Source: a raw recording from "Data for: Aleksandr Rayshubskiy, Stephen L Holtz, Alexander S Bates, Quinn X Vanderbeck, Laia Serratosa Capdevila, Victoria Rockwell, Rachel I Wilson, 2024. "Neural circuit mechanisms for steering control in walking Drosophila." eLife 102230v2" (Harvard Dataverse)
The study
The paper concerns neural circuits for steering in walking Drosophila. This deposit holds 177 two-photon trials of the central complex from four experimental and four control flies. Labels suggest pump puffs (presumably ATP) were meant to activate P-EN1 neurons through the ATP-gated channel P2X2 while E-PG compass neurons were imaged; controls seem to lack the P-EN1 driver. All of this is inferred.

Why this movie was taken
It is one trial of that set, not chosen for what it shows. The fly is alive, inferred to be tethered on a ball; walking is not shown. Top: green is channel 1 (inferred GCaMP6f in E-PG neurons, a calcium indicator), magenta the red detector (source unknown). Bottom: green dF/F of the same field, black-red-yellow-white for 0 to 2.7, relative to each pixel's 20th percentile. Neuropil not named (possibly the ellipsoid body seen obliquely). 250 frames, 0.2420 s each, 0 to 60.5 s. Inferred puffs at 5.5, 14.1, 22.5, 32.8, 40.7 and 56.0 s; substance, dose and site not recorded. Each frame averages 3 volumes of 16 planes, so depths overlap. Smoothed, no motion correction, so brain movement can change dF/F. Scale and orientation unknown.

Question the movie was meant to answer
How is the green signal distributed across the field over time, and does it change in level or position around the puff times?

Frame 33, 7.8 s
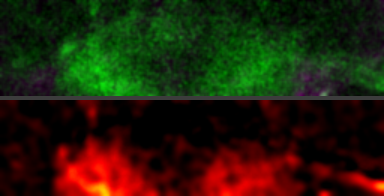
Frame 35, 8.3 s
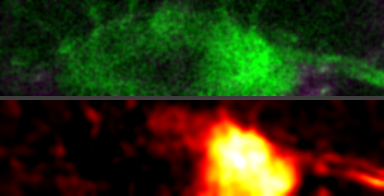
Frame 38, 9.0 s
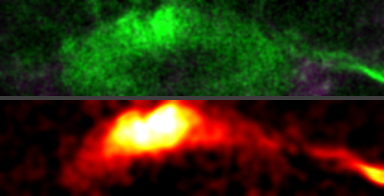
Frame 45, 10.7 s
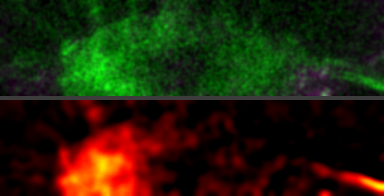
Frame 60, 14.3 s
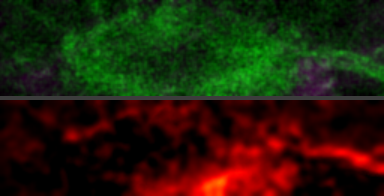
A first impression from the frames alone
All six puffs are followed about a second later by one E-PG bump at the same part of the ring. Seen: the bump lies on the lower rim or near-lobe base at 6.8, 15.1-15.6, 23.3, 33.8, 41.3-41.5 and 57.3 s. It arrived from the far lobe or arch after five puffs and was already there before the second. Raw GCaMP brightness moves with it. Known: P-EN neurons shift the E-PG bump. Inference: a fixed landing site fits a puff that drives a fixed subset of P-EN1 cells better than one that adds a fixed turn to the current heading. Unaided visits (13.6, 36, 51.5 s) mean that single events prove little.

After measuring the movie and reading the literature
Each puff sends the compass to one place
After all 22 puffs in four movies from two flies, the compass signal in the fly's brain was at or near one fixed place on its ring within about a second, as the authors already report for this experiment.

Two tests the claim needs could not be run: ball rotation was not supplied, and only one control could be compared. A third, the slope of post- on pre-puff position, came out inconclusive.

E-PG neurons carry the fly's sense of heading as one bump of activity on the ring-shaped ellipsoid body, and P-EN1 neurons push it during turns. In the source experiment P-EN1 cells carry the ATP-gated channel P2X2 and a pipette puffs ATP onto their dendrites. That this deposit is that experiment is a close inference.

What is seen is firm. In the main movie the bump began mostly in the far lobe and, 0.5-1.2 s after 6 of 6 puffs, lay between -77 and -44 deg, the lower rim and base of the near lobe (R 0.98, p = 0.008). The wedge brightens within about 0.5 s, peaks near 1 s, and the bump has dispersed by 2.5 s. Predicting the landing angle from the fly's other trial, 22 of 22 puffs in four movies from two flies landed within 45 deg and 21 moved closer (p = 0.004-0.008 per movie). Brain motion does not explain it. Averaging of volumes limits timing to about 0.25 s, and the cropped lower edge limits absolute angles, but neither follows the puff times.

Measurements against a simple story: fly 19 pre-puff positions were clustered too (R 0.90); its increments were more clustered than chance; jump size in the main movie was at chance (97 vs 84 deg, p = 0.28). Slopes were 0.26 in fly 19 (null 0.14, p = 0.63) and 0.11 in fly 22 (null 0.65, p = 0.09; 0.26 with weak bumps dropped). The control had chance-level jumps (p = 0.31) yet a clustered landing (R 0.90, p = 0.005) at a similar image angle, and a mean wedge rise of 0.44 (p = 0.012), partly from one large event.

A fixed site still fits better than a fixed turn: landing is more concentrated than increment in both flies, strongly in fly 22 (0.98 vs 0.67). That the same P-EN1 cells fire each time is inference, suggested by a pipette near one bridge glomerulus.

None of this is new. The Methods of PMC12279373 state that 'the bump tended to jump to the same location in every trial', and that puffs were timed by hand to give large jumps, which probably explains the clustered starting positions. Captions place the jump and its controls in Figure 4A-C. Green et al. 2019, cited for the method, could not be opened. What remains is a numerical confirmation.

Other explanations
1. Fixed turn added to heading: disfavoured, not excluded in fly 19 alone (increments R 0.80 and 0.96, above chance, because 10 of 11 puffs began 95 deg or more from the site). Fly 22 argues against it: increments run from -22 to +98 deg, with one ill-defined case, and are less clustered than the shift-null median (R 0.79 and 0.56). The two -22 deg jumps are small and one began from a weak bump. About 7%.
2. Chance or timing of puffs on a moving bump: held-out p 0.004-0.008 in each of 4 movies, 22 of 22 wedge rises. Under 1%.
3. Brain movement, pressure, or projection: no puff-locked red shift large enough. The cropped lower edge may compress angles; landing angles are similar in flies 19, 22 and control 04 (-68, -50, -49 deg), a warning about geometry. About 2%.
4. Puff-driven behaviour not needing P-EN1: walking was unavailable. In the control, amplitude change (p = 0.15) and jump size (40 vs 36 deg, p = 0.31) were at chance, but landing R was 0.90 (p = 0.005) and mean wedge rise 0.44 (p = 0.012); 2 of 10 puffs rose by 0.7 or more (0.71, 1.90) against 21 of 22 experimental puffs, the other rising 0.69. About 5% as main cause.

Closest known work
PMC12279373 (source, opened in parts): nearest known; same preparation, and it states the same-location jump. Left as new: only my numbers.
Green et al. 2019: cited by the source for the method and the jump; not found by search and a guessed id was not in the open collection; not opened.
Green et al. 2017: cited by the source; guessed id not in the open collection, not opened.
PMC5440168 (passages opened): P-EN activation excites E-PGs ex vivo, and E-PG population activity depends on P-EN output; in the passages read, no local puff during walking.
PMC10881397 (passages opened): ATP and P2X2 in the bridge, but in PFL2 cells, read out as steering.
PMC10881393 (passages opened): focal FC2 stimulation sets a goal angle; different cells and variable.
PMC9286743 (search opening only): ring-attractor model, related only.

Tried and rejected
Slope of post- on pre-puff position: I first took it as rejecting a fixed turn, but shifted puff times give low slopes too, so it is withdrawn as decisive. Phase without median subtraction gave the same landing result. Jump size was above the null in 3 of 4 experimental movies, not the main one; wedge or bump amplitude rose in all, though bump amplitude in fly19 trial05 was marginal (p = 0.053). Motion, saturation and duplicate frames were ruled out. fly19 trial11 holds no tissue. Could not be run: regression on ball rotation (walking not supplied), motion-corrected raw volumes, the remaining trials and controls (five-movie limit).

